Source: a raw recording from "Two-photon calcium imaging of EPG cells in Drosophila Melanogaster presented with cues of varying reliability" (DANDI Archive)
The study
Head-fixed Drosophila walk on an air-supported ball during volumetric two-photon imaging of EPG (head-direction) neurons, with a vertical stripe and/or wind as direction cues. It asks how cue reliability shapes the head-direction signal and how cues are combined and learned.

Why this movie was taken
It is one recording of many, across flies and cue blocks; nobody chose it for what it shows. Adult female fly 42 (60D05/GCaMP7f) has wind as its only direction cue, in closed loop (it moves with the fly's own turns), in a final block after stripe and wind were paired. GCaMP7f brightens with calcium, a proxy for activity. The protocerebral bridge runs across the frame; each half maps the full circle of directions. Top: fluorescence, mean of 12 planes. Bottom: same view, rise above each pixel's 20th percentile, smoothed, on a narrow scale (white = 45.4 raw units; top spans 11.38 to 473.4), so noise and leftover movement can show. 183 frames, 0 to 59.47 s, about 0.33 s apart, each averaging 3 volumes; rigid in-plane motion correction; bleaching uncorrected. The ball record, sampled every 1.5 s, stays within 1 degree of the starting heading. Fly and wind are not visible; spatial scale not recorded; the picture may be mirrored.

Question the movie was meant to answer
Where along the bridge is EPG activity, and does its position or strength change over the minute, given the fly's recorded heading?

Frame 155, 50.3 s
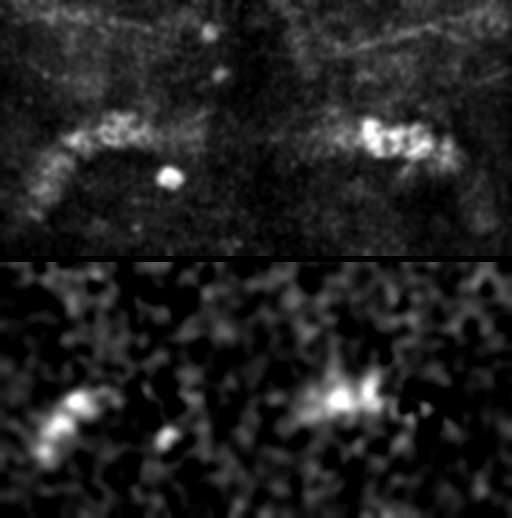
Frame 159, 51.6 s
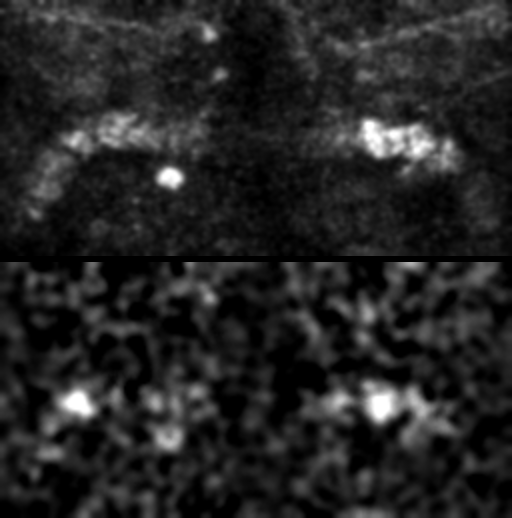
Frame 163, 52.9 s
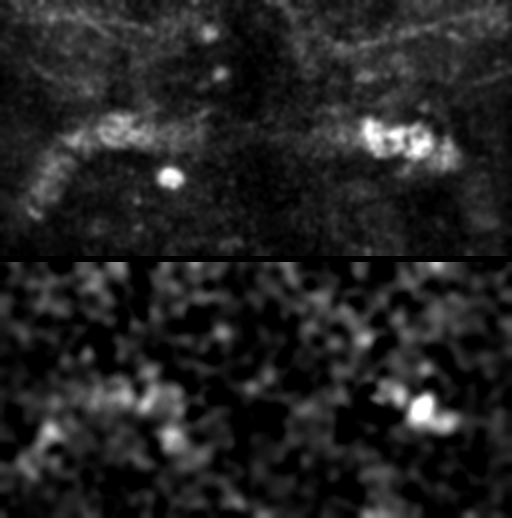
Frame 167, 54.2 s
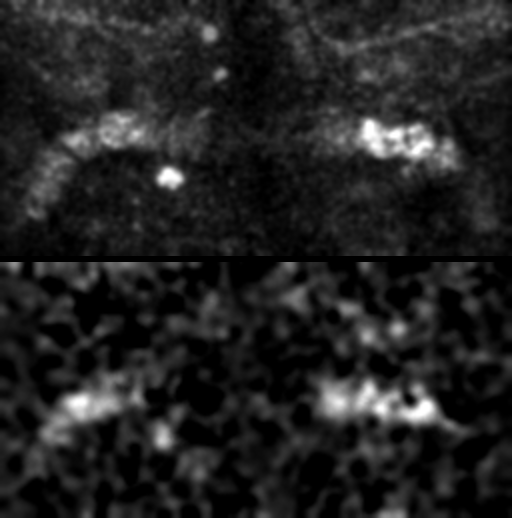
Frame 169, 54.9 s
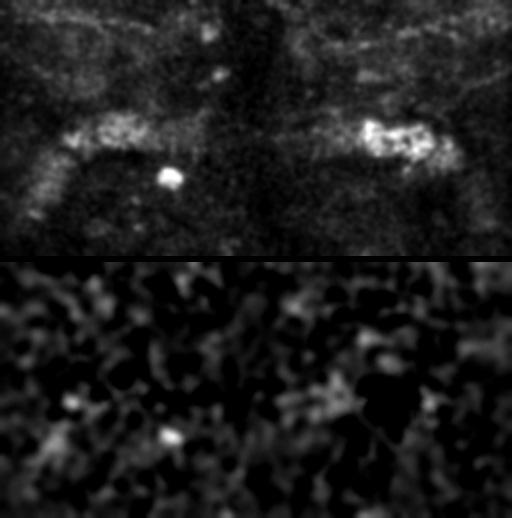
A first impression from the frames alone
Both EPG copies shift about 17 degrees together for about one second with no recorded turn. Seen: from 49.7 to 50.6 s the glomeruli medial to the brighter core and a long stretch of the dimmer copy's lateral arm brighten together while the brighter copy's lateral core falls. By 51.0 s both copies have largely returned. The two-halves map makes this the paired displacement expected of one bump moving around the ring. Known: turning signals normally move the bump. Here the ball record stays within 1 degree, sampled every 1.5 s. Inference: the candidates are internal drift pulled back by the ring or the wind, a turn-and-return missed between samples, or an intended turn (motor or efference signal) that did not rotate the ball. The last would be the most novel, a compass excursion tied to an unexecuted action.

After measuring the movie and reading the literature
Fly compass wobbles while the fly stands still
In one nearly motionless fly, the compass signal slid briefly sideways in both halves of the brain structure that displays it and came back, the largest of four such swings in a minute and similar in size to six seen when the same fly stood still with a visual cue; what causes them was not measured.

What could not be tested comes first: there is no full-rate ball trace, fly video, nozzle position, PEN imaging or single-plane data here, so the cause is open.

The observation holds. Near 50 s the medial flank of the brighter EPG copy rises about 20%, the dimmer copy's lateral arm up to 16%, and the opposite flanks fall about 10%. Decoded separately, both halves move together: about -9 deg by 49.3 s, -17 and -14 deg at 50.0 s, near -3 deg at 51.0 s. Other baselines agree, but a rigid-shift fit gives only -10 and -3 deg: flanks redistribute while the core barely changes, so 17 degrees is soft.

A sideways slip would give the same signs in both halves. Soma and landmarks hardly move and image gradients explain 4-6% of the change. Signal outside the bridge does not predict the phase out of sample, although an in-sample fit captured some of it. Tilt between planes, hidden by averaging 12 planes, is not excluded.

The event is one of 4 paired excursions in this clip, with no frames where the halves moved oppositely; 7 paired frames exceed a time-shifted maximum of 6, a narrow margin. The stronger evidence is the left-right correlation of 0.69 with the event removed, against a null maximum of 0.26, and a pairing map resembling that from real turns in the same fly. The halves contain different cells, so this is shared movement of one bump.

The same fly standing with a stripe shows 6 excursions in 27.5 s, with larger sustained means, 8.7 and 9.3 against 8.1 deg. Wind is therefore not required. Against this, the second of those bouts is partly motion-related, this event is unusual against surrogates of its own clip (p = 0.0002, post hoc), and neither of the other two flies gave a usable repeat. The claim is limited to one fly.

A missed turn is unlikely: at the 49.5 s ball sample the bump is already near -10 deg and heading reads 1 deg, where a matching turn would read about 9. The intended-turn idea has no evidence either way.

The source-paper passages I read exclude immobility from key measures and do not describe this. Nearest in print, Noorman et al. measured start-to-end EPG drift in standing flies in darkness, strongly peaked at zero, and modelled noise-driven diffusion. What is left as new is small: excursions that return within a stop, paired across the bridge. I read it as ordinary compass jitter.

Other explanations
1. Small postural, leg, antennal or nozzle input without ball rotation (about 10%). Untested. The stripe repeat argues against a wind-specific cause.
2. Turn and return missed between ball samples (about 6%). The bump moves about -1.13 deg per degree of heading in the stripe movie (r -0.96). At the 49.5 s sample the bump is already at -9.4/-10.8 deg while heading reads 1 deg, with 0 deg before and after. Calcium lag would put a causative turn earlier. A timing error or an exact out-and-back turn remains possible.
3. Intended, unexecuted turn (about 4%). Nothing here tests it.
4. Residual tissue motion or axial tilt (about 4%). An in-plane leftward slip would give the same signs in both halves; landmarks, gradients and out-of-sample prediction argue against it in this clip. Axial tilt is untested, and the in-sample fit and the second stripe bout count in its favour.
5. Pixel noise (about 1%): left/right half-difference SD 1.7 deg; 0 opposite-sign frames.
Projection and averaging: the mean of 12 planes can turn axial tilt into flank changes, and this is not excluded. Averaging 3 volumes blurs time and cannot by itself make paired shifts. The 20th-percentile display exaggerates small changes, but I measured the top panel. The clip was chosen for turning, not for this event.

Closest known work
Nearest: PMC11537979 (Noorman 2024; passages opened). Same: EPG bump change measured while flies stand still (zero rotational and translational velocity, over 300 ms), drift strongly peaked at zero; noise-driven diffusion modelled. Differs: darkness, ellipsoid body, start-to-end drift. Left as new: second-scale excursions and returns within a stop, paired across the bridge halves, in one fly.
PMC5440168 (passages opened): E-PG bump tracks turns and drifts in darkness; no standing excursions in passages read.
PMC13450861 (passages opened): model treating bump fluctuations as sampling; no new recordings of this.
PMC10166860 (passages opened): zebrafish, spontaneous phase drift over 25 s without swims.
PMC10060160 (passages opened): mouse drift in darkness.
PMC10881393 (passages opened): EPG and FC2 phase; excludes standing in key analyses.
PMC4704792 not available.

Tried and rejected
In-plane shift (rejected). Non-bridge signal as driver: in-sample R2 0.26 but out-of-sample -0.03. Own-clip percentile baseline: unusable, because it subtracts a bump that hardly moves. Decoding fly 45 and the short fly 34 stripe bout: halves disagree, so no drift is claimed. Correction to my first draft: the non-bridge fraction of the shift is 2, 27, 4, 19 and 36% in frames 152-156. One guessed id was an unrelated paper.

